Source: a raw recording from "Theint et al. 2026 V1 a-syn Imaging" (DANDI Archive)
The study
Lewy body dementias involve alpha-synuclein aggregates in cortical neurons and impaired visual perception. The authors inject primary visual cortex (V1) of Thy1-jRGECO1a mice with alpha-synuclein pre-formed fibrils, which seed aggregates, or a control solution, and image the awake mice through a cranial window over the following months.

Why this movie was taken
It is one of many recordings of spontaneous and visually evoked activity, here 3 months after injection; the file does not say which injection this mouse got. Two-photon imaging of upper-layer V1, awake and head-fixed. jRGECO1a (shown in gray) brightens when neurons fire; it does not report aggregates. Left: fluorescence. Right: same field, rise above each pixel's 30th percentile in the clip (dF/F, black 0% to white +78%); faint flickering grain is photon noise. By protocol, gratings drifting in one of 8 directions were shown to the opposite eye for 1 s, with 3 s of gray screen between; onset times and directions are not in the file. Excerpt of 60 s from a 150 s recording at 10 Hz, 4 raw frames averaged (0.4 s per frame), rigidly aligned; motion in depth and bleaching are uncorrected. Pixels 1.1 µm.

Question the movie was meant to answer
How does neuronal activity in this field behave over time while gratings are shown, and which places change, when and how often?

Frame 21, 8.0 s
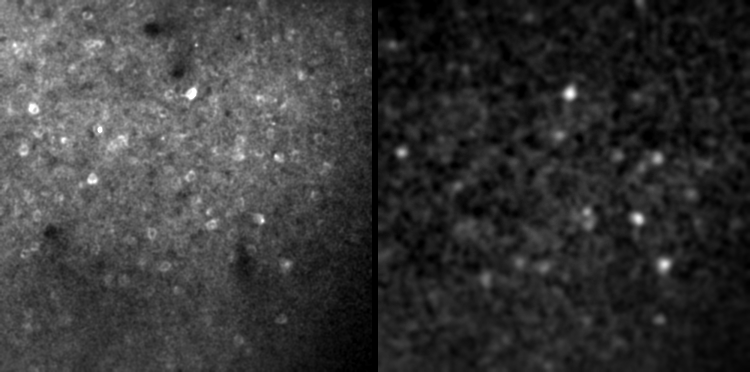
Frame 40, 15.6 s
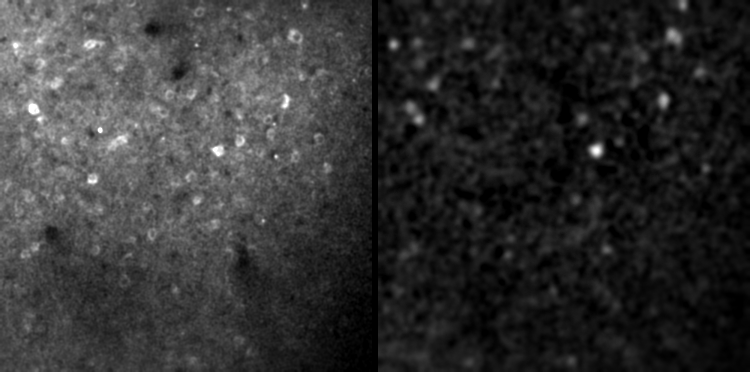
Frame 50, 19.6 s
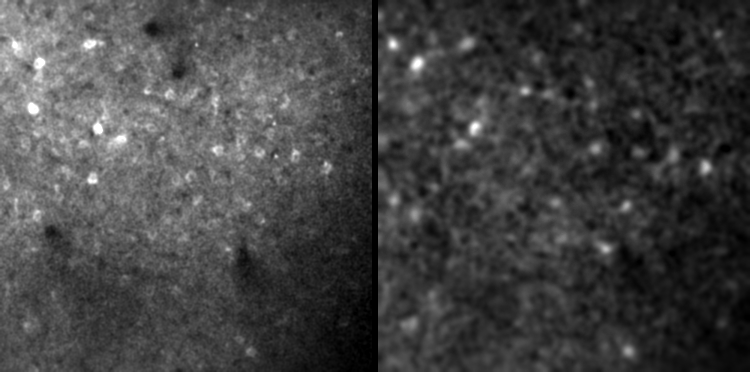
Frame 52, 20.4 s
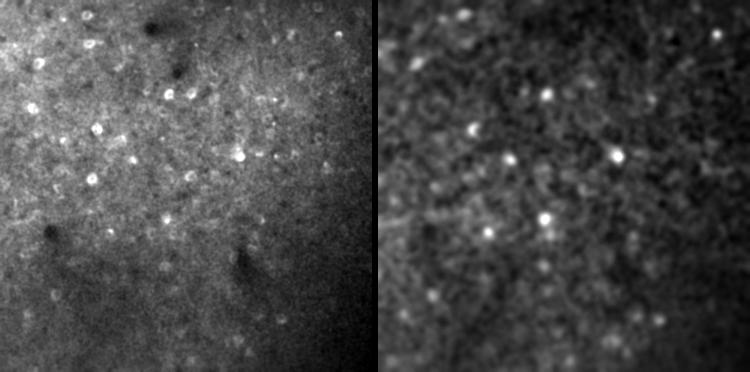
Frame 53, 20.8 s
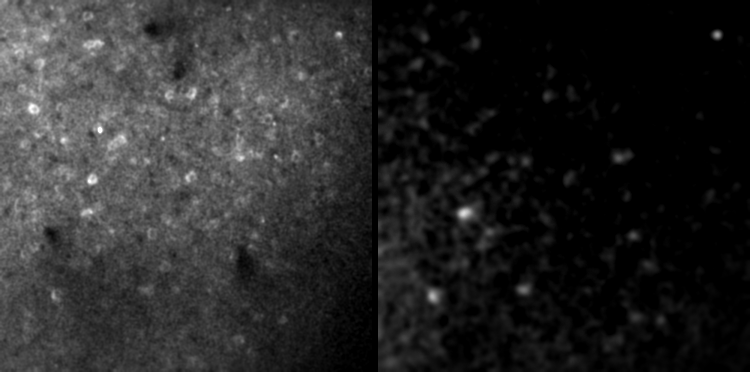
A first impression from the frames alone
A neuron that fires in the population's troughs, repeatedly about 0.8-1.2 s after multiples of 4 s. In the contact sheets a spot at nearly the same place is raised at 4.8, 16.8, 25.2, 37.2 and 48.8 s, when almost everything else is at or below baseline. Modulo the 4 s cycle these times are 0.8, 0.8, 1.2, 1.2 and 0.8 s. I do not see it among the strong cells in the peak frames at 0.0, 20.4, 40.0 or 48.0 s. The summary noted a below-centre cell that lights up in silence, but not this repeated phase. Inference: it may be an off-response or post-stimulus cell, or one released from inhibition when shared drive ends. Positions differ by up to about half a soma (mainly 16.8-25.2 versus 48.8 s), so two adjacent cells are possible. The 48.8 s event is weak.

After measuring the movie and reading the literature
A visual-cortex cell fires just after its neighbours
In one minute of film, one neuron in a mouse's visual cortex lit up strongly on 3 of 15 rounds of a 4-second visual cycle, each time just after most neighbouring cells had peaked and gone quiet; it may be a late response to a preferred grating, but this could not be tested directly.

Two things could not be settled. Stimulus times are not in the file, so no response can be called an OFF response from these data; and the strictest tuning test was negative.

What is seen is narrow. One soma just below centre brightens strongly in 3 of 15 cycles, at 4.8, 16.8 and 24.8 s, all 0.8 s into the 4 s cycle. Raw fluorescence rises 29-40% while the neuropil around it falls. Most active cells peak at phase 0-0.4 s, and the field drops steeply at 0.8 s. The first reader's list needs pruning: 25.2 s is decay, 37.2 s is modest, 48.8 s is a level cell above a sinking background, and 8.0 s is an event at the population phase. The supposed companion is an ordinary cell still decaying.

The 4 s locking itself belongs to vision: 78 of 198 active ROIs here and about a fifth in two other mice, against chance in three black-screen movies. Motion, light leak and repeated frames find no support. Averaging limits timing to 0.4 s, and the 60 s excerpt to 15 cycles.

Is the cell special? Of 106 cells with at least three transients it fires at the lowest field level, but it was chosen for that, its raw phase locking is p=0.03, and one black-screen cell comes close. No such phase-locked cell appeared in five other movies.

Why late? The trough is a poor cause: the deepest troughs bring almost no raw rise, and amplitude does not follow the drop (r -0.04), although it is larger in deeper troughs at fixed phase. There is moderate evidence that the cell prefers certain stimuli. Distant cells show similar patterns on the reader's five cycles (p=0.0013), and amplitude over 0.8-1.2 s is predicted from those patterns (p=0.018-0.044). But the three strong cycles alone give p=0.055, raw amplitude at 0.8 s gives p=0.13, and the 24.8 s event fits poorly. A second late cell fires on other cycles, but its own tuning is not significant.

A tuned late response, OFF or delayed ON, is therefore the best guess at about 60%, with chance next at about 20%. Orientation-selective late activity after gratings is already published for awake mouse V1, in a paper that calls OFF responses well known (PMC4537103); only the example is new. The source paper could not be opened. Nothing here bears on alpha-synuclein.

Verdict: a real late-firing cell, sparser and less regular than claimed, probably ordinary.

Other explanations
1. Chance: the most trough-like of about 106-111 cells with a few sparse events: about 20%. For: raw phase p 0.03 uncorrected; 3 strong events; one black-screen cell of 49 also reaches z -1.0. Against: from the a check histogram (42 of 698 transients at 0.8 s) about 0.02 such cells are expected with three of three at 0.8 s (rough inference, independence assumed, weak events ignored).

2. Release from inhibition when shared drive ends: about 12%. For: at fixed phase 0.8 and 1.2 s amplitude is larger in deeper troughs (r -0.37, -0.62, partly neuropil subtraction). Against: the deepest troughs (29.6, 42.0, 49.2 s) show raw levels of only +3, +5, -4% over baseline; 16.8 and 24.8 s are not among the 15 deepest frames; no relation to the drop in field per cycle (r -0.04).

3. Neuropil-subtraction or percentile-baseline artefact: under 5% for the 3 strong events; the main account of 29.2 and 48.8 s.

4. Focus or lateral movement: about 3%.

5. Two touching cells: possible for the 8.0 s event (centroid 210.9 against 213-215); not for the timing of the three main events.

6. Arousal or running rather than orientation as the source of pattern groups: not testable, no behaviour record.

7. Alpha-synuclein: untestable, injection unknown.

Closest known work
PMC4537103 (Funayama 2015; opened in passages) is the nearest. Same: awake mouse V1 layer 2/3, gratings, an early and a delayed response that is orientation selective and also seen with calcium imaging; it mentions the well-known, shorter OFF response. Differs: flashed gratings of 17-50 ms and a late response of about 2 s in virtually all cells; here 1 s drifting gratings and a brief event in one cell without a clear early peak. What is left as new is only this one example.

PMC7092962 (opened in passages): V1 grating responsiveness by depth; no offset responders in the matched passages.

Abstract only: PMC5519560, visually driven neuropil; PMC9072422, ON/OFF domains in mouse V1; PMC13171287, soloist and chorister neurons in macaque, weak coupling rather than firing in the trough.

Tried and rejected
- Light leak, lateral drift, focus change, duplicated frames: no support.
- Averaging and excerpting: four raw frames are averaged, so timing is known only to 0.4 s and the lag behind the population is only one or two frames. Averaging cannot create a single-soma raw rise of 29-40%. The 60 s excerpt gives only 15 cycles and could have caught a lucky run; the other 90 s are not available.
- 'Companion' as a second trough cell: rejected.
- Deep troughs as sufficient cause: rejected.
- Pattern match of event cycles at 1.6-2.8 s: none (p 0.3-0.95); cycles 1,4,9,12 give p=0.026 at 3.2-3.6 s, which is unexplained.
- Tuning from raw 0.8 s amplitudes or from the 3 strong cycles alone: not significant.
- A large class of late cells: 3 of 66 phase-locked ROIs peak at 0.8-1.2 s under strict rules; one, (240,141), shows no raw rise at 0.8 s in any cycle (maximum +4%), although its trace passes the tuning test (p about 0.01), a warning that this test can pass without clear events. The looser 9 of 78 is inflated by full neuropil subtraction.
- Stimulus alignment and re-finding the cell: not possible.

